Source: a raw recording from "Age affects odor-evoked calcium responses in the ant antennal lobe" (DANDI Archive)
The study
The authors use volumetric two-photon calcium imaging in living clonal raider ants (Ooceraea biroi) to ask whether odour coding in the antennal lobe differs between young, nurse-like ants (about two weeks old) and older, forager-like ants (about two months old). Ants were given five general odorants, two alarm pheromones, or the paraffin oil solvent.

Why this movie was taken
It is one recording of many, a solvent control: a 61-day-old worker given paraffin oil alone, triggered from 2.4 to 7.4 s. GCaMP6s (brighter when calcium rises) is expressed in Orco-positive olfactory sensory neurons, whose axons end in the glomeruli. Right antennal lobe; up is lateral, right is anterior, though the picture may be rotated or mirrored. Top row: mean of 4 planes 25-70 µm deep; bottom row: mean of 4 planes 85-130 µm deep. Left: fluorescence; right: change from the mean of the first 3 volumes (dark grey none, brighter a rise, black a fall). 40 volumes, 1.21 s apart, 0 to 47.18 s; 0.385 µm per pixel. Only 8 of 33 planes are used, so other glomeruli are missed. Planes are aligned in x and y only; depth shifts can cause flicker or bright and dark mottling, and bleaching slow dimming.

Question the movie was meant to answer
Does fluorescence in the antennal lobe change around the solvent stimulus, and if so when and where, or can any change be put down to movement or bleaching?

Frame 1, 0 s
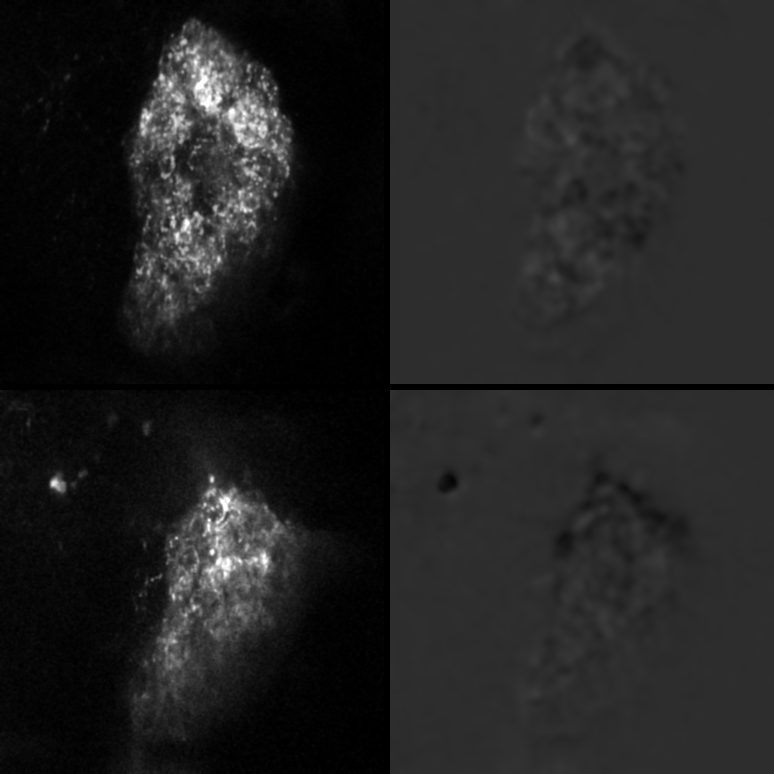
The olfactory sensory neurons are at rest, about 2.4 s before the paraffin oil arrives. Their cell bodies lie in the antenna, and their axons run to the antennal lobe, where they end in glomeruli, generally one receptor type to each. Odorant receptors work with Orco as cation channels. When an odour opens them, the neurons fire, calcium enters their terminals and transmitter reaches projection neurons and local interneurons. GCaMP6s reports that presynaptic calcium, so activation should brighten whole glomeruli. Solvent alone tests whether airflow, the oil or spontaneous activity can do this without an added odorant.

Resting GCaMP6s already outlines the lobe: dense, punctate terminals surround a darker core in the shallow planes, probably neuropil with few Orco-positive endings, and a narrower field of terminals continues in the deep planes. Brightness here mixes expression, terminal density and resting calcium, so brighter regions need not be more active.

The terminals depart little from baseline, which includes this volume. The deep lobe's lateral margin and an isolated bright body outside it, perhaps autofluorescent, both read below baseline. A shared dip at edges and outside the lobe, rather than in whole glomeruli, suggests tissue movement or a depth shift, not inhibition.

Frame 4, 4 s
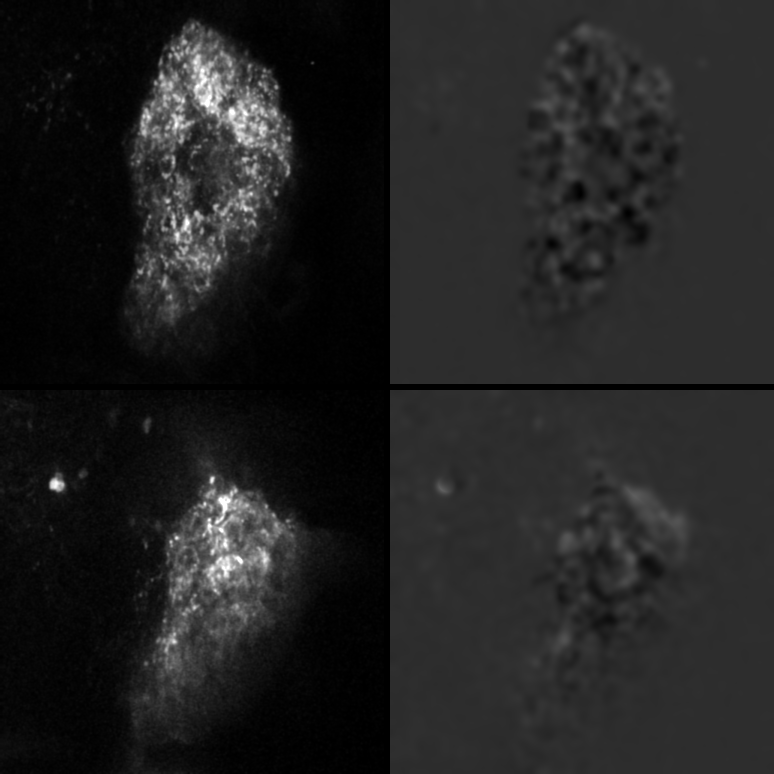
The sensory terminals show no clear solvent response about 1.2 s after the trigger. If paraffin oil activated a receptor type, calcium should rise across its whole glomerulus. Instead, the shallow terminals show rises and falls side by side, finer than a glomerulus, and similar mottling was already there before the trigger. This fits small depth movements of the brain, perhaps from muscle contraction or haemolymph pumping, that carry different terminals through the focal planes. One central patch now below baseline was bright before the stimulus, which raised its own baseline, so its darkness need not mean inhibition.

The deep lobe's anterolateral margin is the one place to watch: it rises broadly, faintly around the trigger and more clearly now. Its low first volume pulled its baseline down, terminals beside it fall, their texture has changed, and the isolated body outside shifts too. Movement is therefore likelier, but weak glomerular activation cannot be excluded, and delivery delay could postpone a response.

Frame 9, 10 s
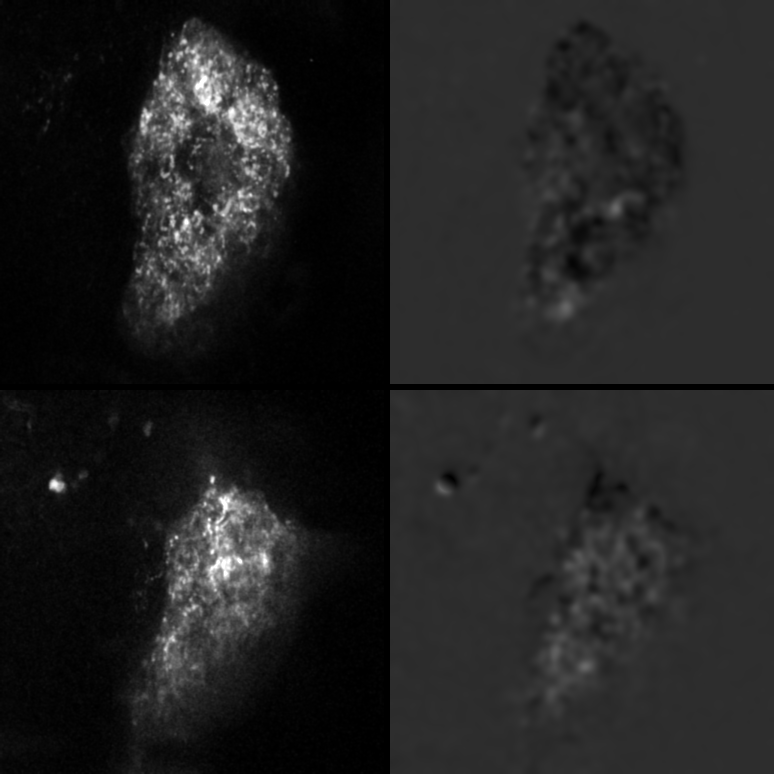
The sensory terminals show no clear, sustained solvent response during the stimulus or in the 2 s or so after it. The anterolateral rise in the deep lobe peaks at only about 8%, fades while paraffin oil is still on and is gone by 7 s. Adaptation could shorten a response, but in this same ant isopropanol drives a compact deep site, about 12 µm across, that passes 50% and outlasts the odour; nothing like it appears here.

Instead, the brain appears to move. The shallow terminals keep one arrangement from 2.4 to 7 s and another from 8 s. While the first lasts, an anterior-medial patch about 13 µm across, near glomerular size, sinks to roughly 20% below baseline at 6 s, then partly recovers. Its size and timing make inhibition conceivable, but its baseline was raised by one bright volume at 1 s, and it eases as the surrounding pattern changes. The deep pattern also changes abruptly by 7 s, and the isolated body outside the lobe splits into a rise and a fall, as a displaced object would.

By 10 s the deep terminals read mildly above baseline, most toward the medial-posterior end, while most shallow terminals read below. Bleaching could not produce the rise. Two small shallow patches brighten, centrally and at the medial tip, so a weak delayed response there remains possible if it persists.

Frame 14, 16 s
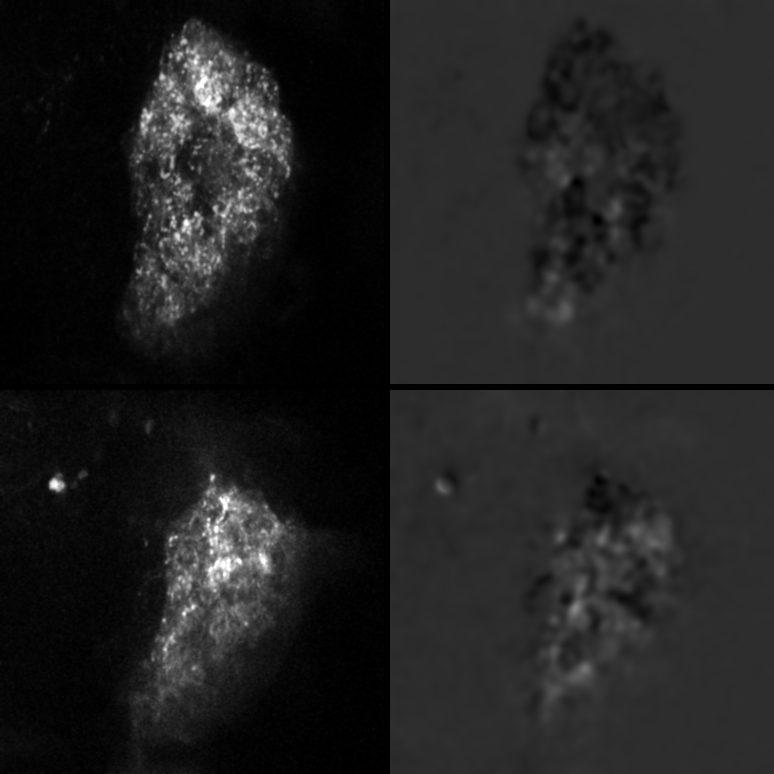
The sensory terminals still show no convincing solvent response, now almost 9 s after paraffin oil ended. Of the two shallow patches flagged earlier, the central one fragments and weakens, whereas the one at the medial tip persists. Persistence alone does not make it a response: the deep terminals at the medial-posterior end also stay raised, while the lateral tip is below baseline at both depths and darkens further in the deep planes. A lateral-to-medial gradient shared by both depths suggests the brain has settled in a slightly shifted or tilted position. The isolated body outside the lobe agrees, still dark on its lateral side and bright on its medial side. Lingering presynaptic calcium at the medial tip cannot be excluded.

Elsewhere the deep mottling keeps rearranging. The anterolateral terminals brighten, fade and brighten again between neighbouring volumes, more like small depth movements than a glomerulus responding. Bleaching may add to the broad shallow dimming, but cannot explain the deep rises.

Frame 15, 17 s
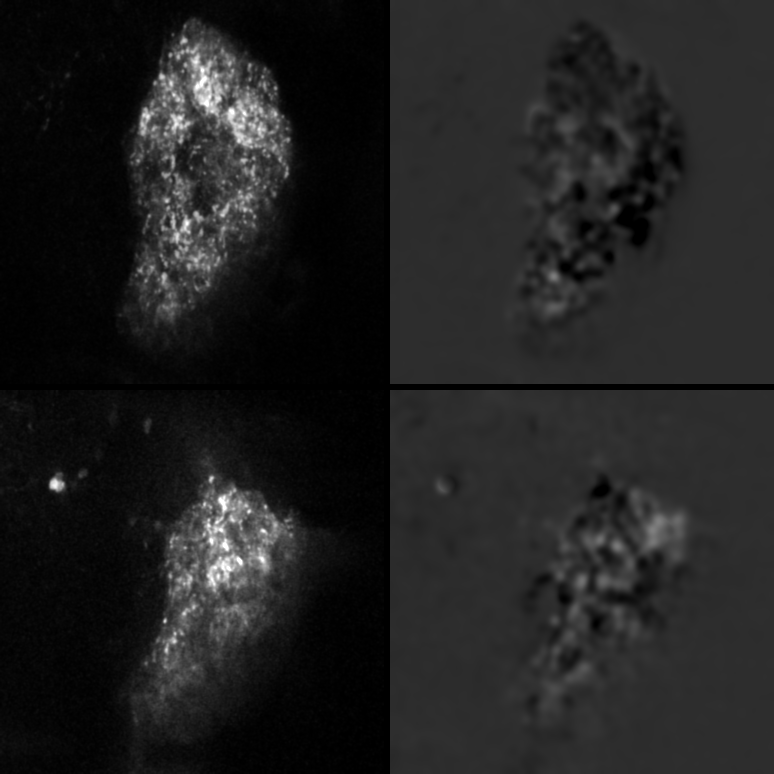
The antennal lobe probably shifts again about 10 s after paraffin oil ended, and the sensory terminals still give no response that can be tied to the solvent. Within one volume, the shallow terminals along the anterior margin and across the medial half fall well below baseline, while those on the posterior side recover. This ends the shallow arrangement that had held since about 8 s and brings back one much like that during the stimulus, including the dark anterior-medial patch. That patch is near glomerular size, so GABA from local interneurons could in principle lower its presynaptic calcium, but a return together with the whole surrounding pattern fits tissue coming back to an earlier depth. Bleaching is too slow.

In the deep planes, the anterolateral terminals brighten up to and slightly beyond the former lobe edge. The strongest part rises by about a third over some 13 µm, close in extent to the site isopropanol drives in this ant, though weaker. It was already 12% up before the shift, so spontaneous calcium in a glomerulus is a real alternative to terminals moving into the planes.

The medial-tip patch breaks into fine mottling and weakens in this same volume, as moving tissue would. The shallow lateral-to-medial gradient has partly given way to a posterior-to-anterior one.

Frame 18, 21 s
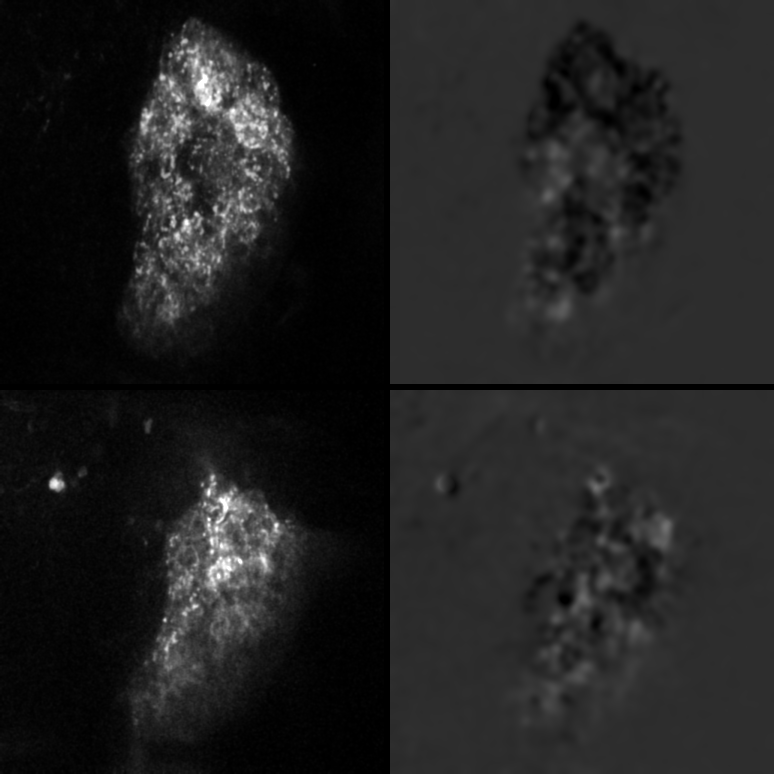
The antennal lobe keeps moving, and its sensory terminals still show no convincing solvent response 13 s after paraffin oil ended. The shallow deficit eases by 18 s and returns along the anterior margin by 19 s. By 21 s it covers most of the lateral half, while the very dark anterior-medial patch recovers from about 18% to 5% below baseline. With that recovery, a ring-like outline about 10 µm across, last clear there at 1 s, comes back into view. Its terminals had probably left the sampled planes, which explains the deficit better than inhibition or bleaching. Other rings were visible from the start, so these outlines are stable structures, perhaps glomerular rims. In the deep planes, the lateral tip changes from dark to a small bright ring, and the isolated body, now bright posteriorly and dark anteriorly, indicates a new displacement.

The deep anterolateral rise falls from about 31% to 14% in four volumes and shrinks around one bright spot. A fading calcium transient could look like this, so spontaneous activity stays open there; a solvent response is unlikely, since the rise peaked almost 10 s after the oil ended. The shallow medial-tip patch stays compact at about 20%, having dimmed only in the volume at 17 s, and its persistence alone does not tie it to the solvent.

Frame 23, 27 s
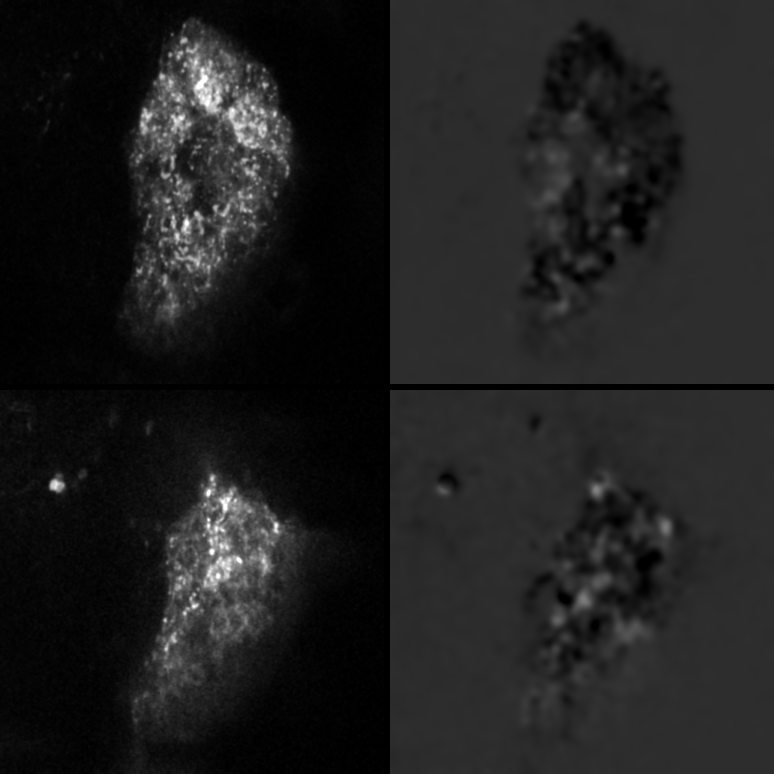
The sensory terminals still give no convincing solvent response, now about 19 s after paraffin oil ended, and the two rises kept open as possible calcium signals both lose ground. The shallow medial-tip patch shrinks to a thin crescent as terminals beside it fall well below baseline. The broad part of the deep anterolateral rise has largely gone by 25 s, leaving a spot about 5 µm across that stays near 30% above baseline. The broad fading could be calcium clearing or tissue moving away. The steady spot, smaller than a glomerulus is likely to be, looks more like a bright terminal that has come into the planes. A small deep central-posterior patch, raised since about 16 s, also persists at just over 20%.

The brain appears to shift again by 22 s, when the isolated body turns dark laterally and bright medially and a smaller body nearby falls below baseline; both largely hold that state afterwards. Within the shallow lobe, the lateral tip recovers for about one volume at 23 s, and the anterior-medial patch, only 5 to 6% down until then, darkens again from 24 s to about 20% by 27 s. Deep terminals increasingly read below baseline. Bleaching may contribute, since the lobe has dimmed by about 10% shallow and 5% deep, but it cannot explain the persistent bright spots or the patch that darkens, recovers and darkens again.

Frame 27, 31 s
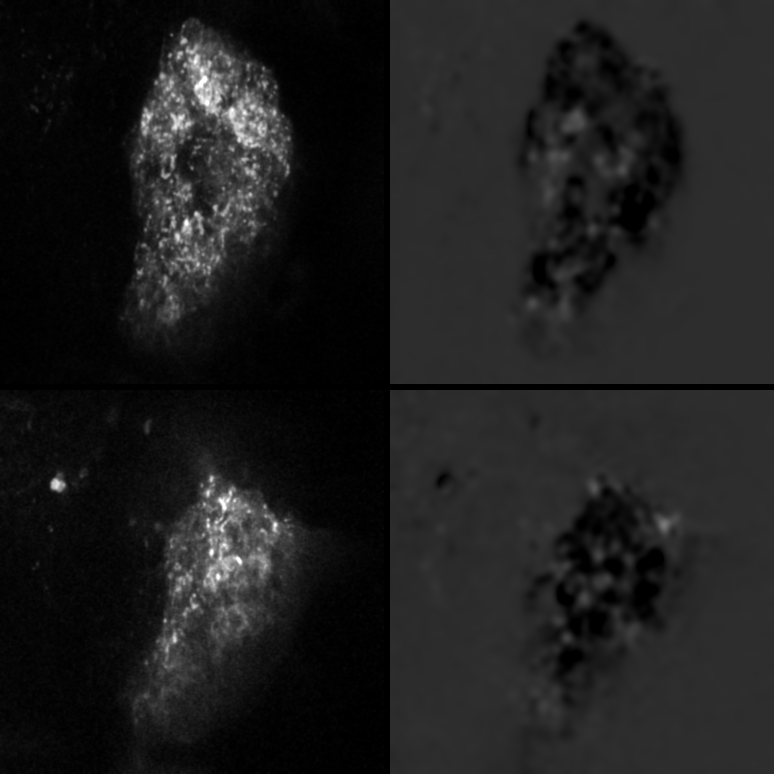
The sensory terminals still show no solvent response, and the antennal lobe instead appears to shift again more than 20 s after paraffin oil ended. At 28 s a streak along the deep anterolateral margin brightens for one volume, just as the isolated body splits more strongly into a rise and a fall. By 29 s both have faded and the body reads only below baseline, as if part of it has left the sampled planes.

From 29 to 31 s the deep terminals darken progressively, their central and medial-posterior rises shrinking, while the shallow posterior margin joins the anterior one below baseline. Dimming at both depths could include bleaching, but its pace and patchiness favour a depth shift. Some deep dark patches are now rounder and perhaps close to glomerulus size, so lower resting calcium cannot be excluded by size alone, though nothing ties it to the solvent.

The small deep anterolateral spot survives at the lobe's edge, where displacement matters most, and a small central shallow patch brightens at 31 s, too briefly to interpret.

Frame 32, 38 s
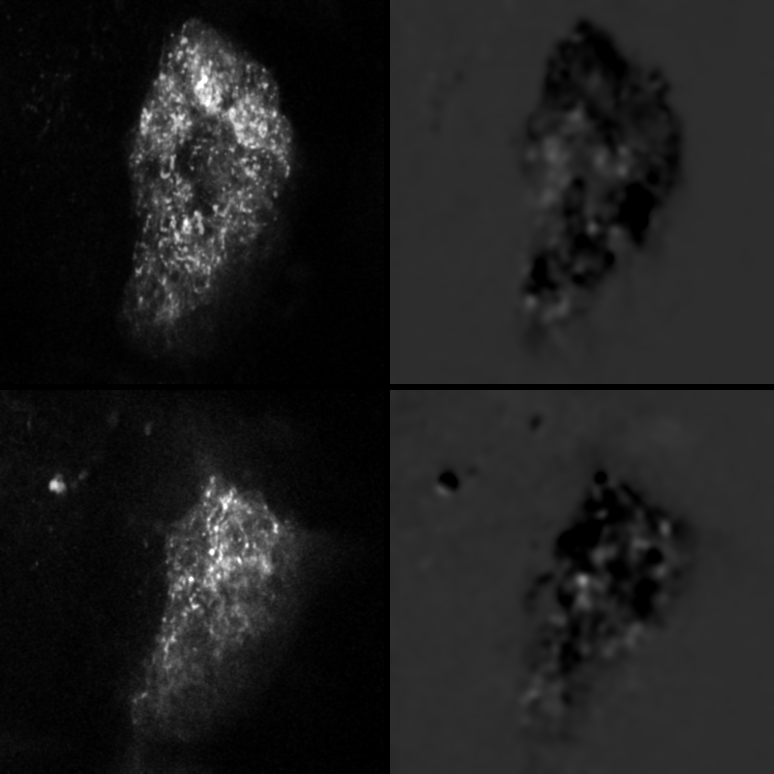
The sensory terminals still show no solvent response about 30 s after paraffin oil ended, and the antennal lobe appears to keep shifting under them. At 34 s the shallow mottling sharpens and the anterior deficit deepens for one volume, then eases by 35 s. In that volume the shallow terminals resemble their arrangement at 5-7 s more than that of most later volumes, so the brain probably revisited an earlier depth, this time with no stimulus. Around 35 s, the deep anterolateral spot loses its outer part, and by 38 s little of it is left. The deep lateral tip turns from a faint rise to a compact dark spot, and the isolated body darkens laterally while keeping a bright medial rim. Such coordinated changes inside and outside the lobe favour displacement over calcium.

The rounder deep dark patches, which I thought might be glomeruli with lower resting calcium, break up anteriorly while darkness spreads posterolaterally by 38 s, which weakens that reading. The brief central shallow patch is gone by 33 s. The small deep central-posterior patch, raised from 16 to 29 s and then lost, starts to return from 35 s. Spontaneous calcium there remains possible, but reappearance in the same place also fits the same terminals coming back into the planes.

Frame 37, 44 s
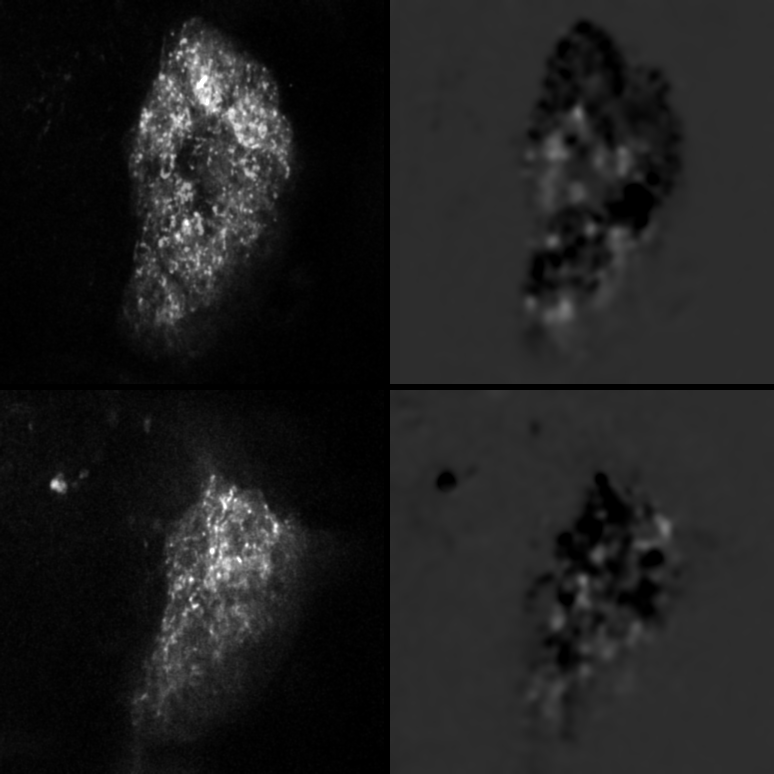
The sensory terminals still show no solvent response about 36 s after paraffin oil ended. The largest rise of this interval is shallow: terminals on both sides of the dim core brighten from about 39 s, most on its posterior side, where a small patch reaches roughly 25% above baseline by 44 s. This is about 30 s too late for the oil. Terminals left faint in the early baseline have probably moved into the planes, though spontaneous calcium cannot be excluded. The lobe-wide dimming also stops and partly reverses after about 36 s at both depths, which bleaching cannot do.

The antennal lobe probably shifts once more, near 41 s. The deep central-posterior patch grows until 40 s, then dims and fragments within one volume. In that same volume a medial-posterior dark patch deepens, the deep anterolateral spot starts to return, and the isolated body, whose bright rim was gone by 39 s, darkens again after a partial recovery. Calcium in one glomerulus could not link these sites, whereas tissue moving in depth could.

The anterolateral spot strengthens through 44 s, and the shallow medial-tip patch also brightens again. Their return in familiar places suggests the same terminals re-entering the sampled planes, though recurrent spontaneous activity cannot be excluded. The shallow anterior-medial deficit persists.

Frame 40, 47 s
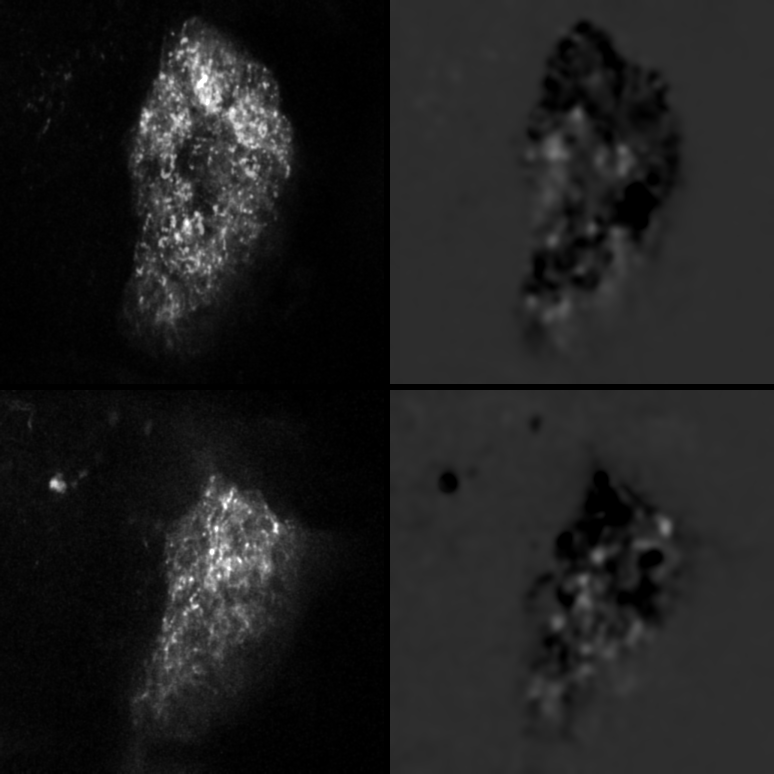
The sensory terminals end the recording without a detectable solvent response, almost 40 s after paraffin oil stopped. The shallow rise beside the dim core peaks near 45 s, at about 30% posteriorly, and is fading by 47 s, most on its lateral side, as the shallow pattern shifts once more. The deep medial-posterior dark patch spreads at 45 s and breaks up by 46 s, faster than bleaching could reverse. The deep anterolateral spot dips at 46 s and recovers by 47 s, while the shallow medial-tip patch fades, so neither builds into a rise across a glomerulus.

The isolated body stays below baseline throughout. It probably lies partly outside the sampled planes, though bleaching could contribute there and to the dim shallow lateral and anterior margins. The lobe ends about 12% dimmer than at the start at both depths.

Across the recording, no glomerulus-wide rise began with the solvent and held. Most changes were ragged, shifted abruptly or coincided with changes outside the lobe, so movement explains most of them, with some bleaching likely. Two changes were near glomerular size: the recurring shallow anterior-medial deficit, best explained by movement, and the deep anterolateral rise near 17 s, where spontaneous calcium remains possible. Weak, brief or unsampled responses also remain possible in this single trial.

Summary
Olfactory sensory neurons carry odour signals from the antenna to antennal-lobe glomeruli. Odorant receptor-Orco channels excite them, calcium enters their terminals, and transmitter reaches projection neurons and local interneurons. GCaMP6s reports calcium in the terminals, so a driven receptor type should brighten its whole glomerulus.

At rest (0 s), terminals already outlined the lobe. During paraffin oil (2.4-7.4 s) the shallow terminals kept one arrangement until 7 s, with an anterior-medial patch sinking about 20% by 6 s, while a deep anterolateral rise reached only 8% and was gone by 7 s. By 10 s most shallow terminals read below baseline and deep ones mildly above. The pattern shifted again near 17, 22, 28, 34 and 41 s, often as an isolated body outside the lobe also changed, so the brain probably moved in depth. The deep anterolateral terminals rose by about a third near 17 s and faded over some 5-8 s, leaving a small spot. Both depths dimmed by about 15% by 36 s, then partly recovered as shallow terminals beside the dim core brightened to 44-45 s.

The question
Partly answered. Fluorescence changes, but I saw no glomerulus-wide rise that began with the solvent and held. In the same ant, isopropanol drove a deep site about 12 µm across past 50%, outlasting the odour, so such a response is detectable. The main changes during the stimulus are the anterior-medial dip and the faint anterolateral rise. The dip's shallow pattern returned near 17 and 34 s without a stimulus, and a ring of terminals reappeared where the patch recovered at 21 s, which favours movement. Whether the stimulus itself moved the brain cannot be told from one trial. Bleaching probably adds to the broad dimming, but cannot explain recoveries or bright spots. The movie cannot exclude weak or brief responses, spontaneous calcium (most plausibly the rise near 17 s), or activity in unsampled glomeruli. In honeybees clean air alone can activate glomeruli (PMC8691435), so a solvent puff need not be silent.

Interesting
1. The shallow anterior-medial patch darkens at 6 and 17 s, recovers at 21 s, and is strongly dark from 31 s. It is 13-19 µm across, so presynaptic inhibition of a glomerulus is possible, but a ring of terminals leaving the planes is likelier (low confidence in inhibition). Test: track it through all 33 planes with a calcium-insensitive red marker, and block GABA receptors.

2. Terminals form ring-like outlines, some visible from 0 s and others that come and go. Sensory axons may concentrate in glomerular rims, as some do in honeybees (PMC4148592), leaving centres for other neurons (moderate confidence). Test: label Orco axons, projection neurons and synapses together at high resolution.

3. The deep anterolateral rise near 17 s is about as wide as the isopropanol site and fades smoothly, like a spontaneous calcium transient, but it lies at an edge and overlaps a shift (low to moderate confidence in calcium). Test: record without stimulation alongside a calcium-insensitive red marker and see whether that glomerulus brightens alone.

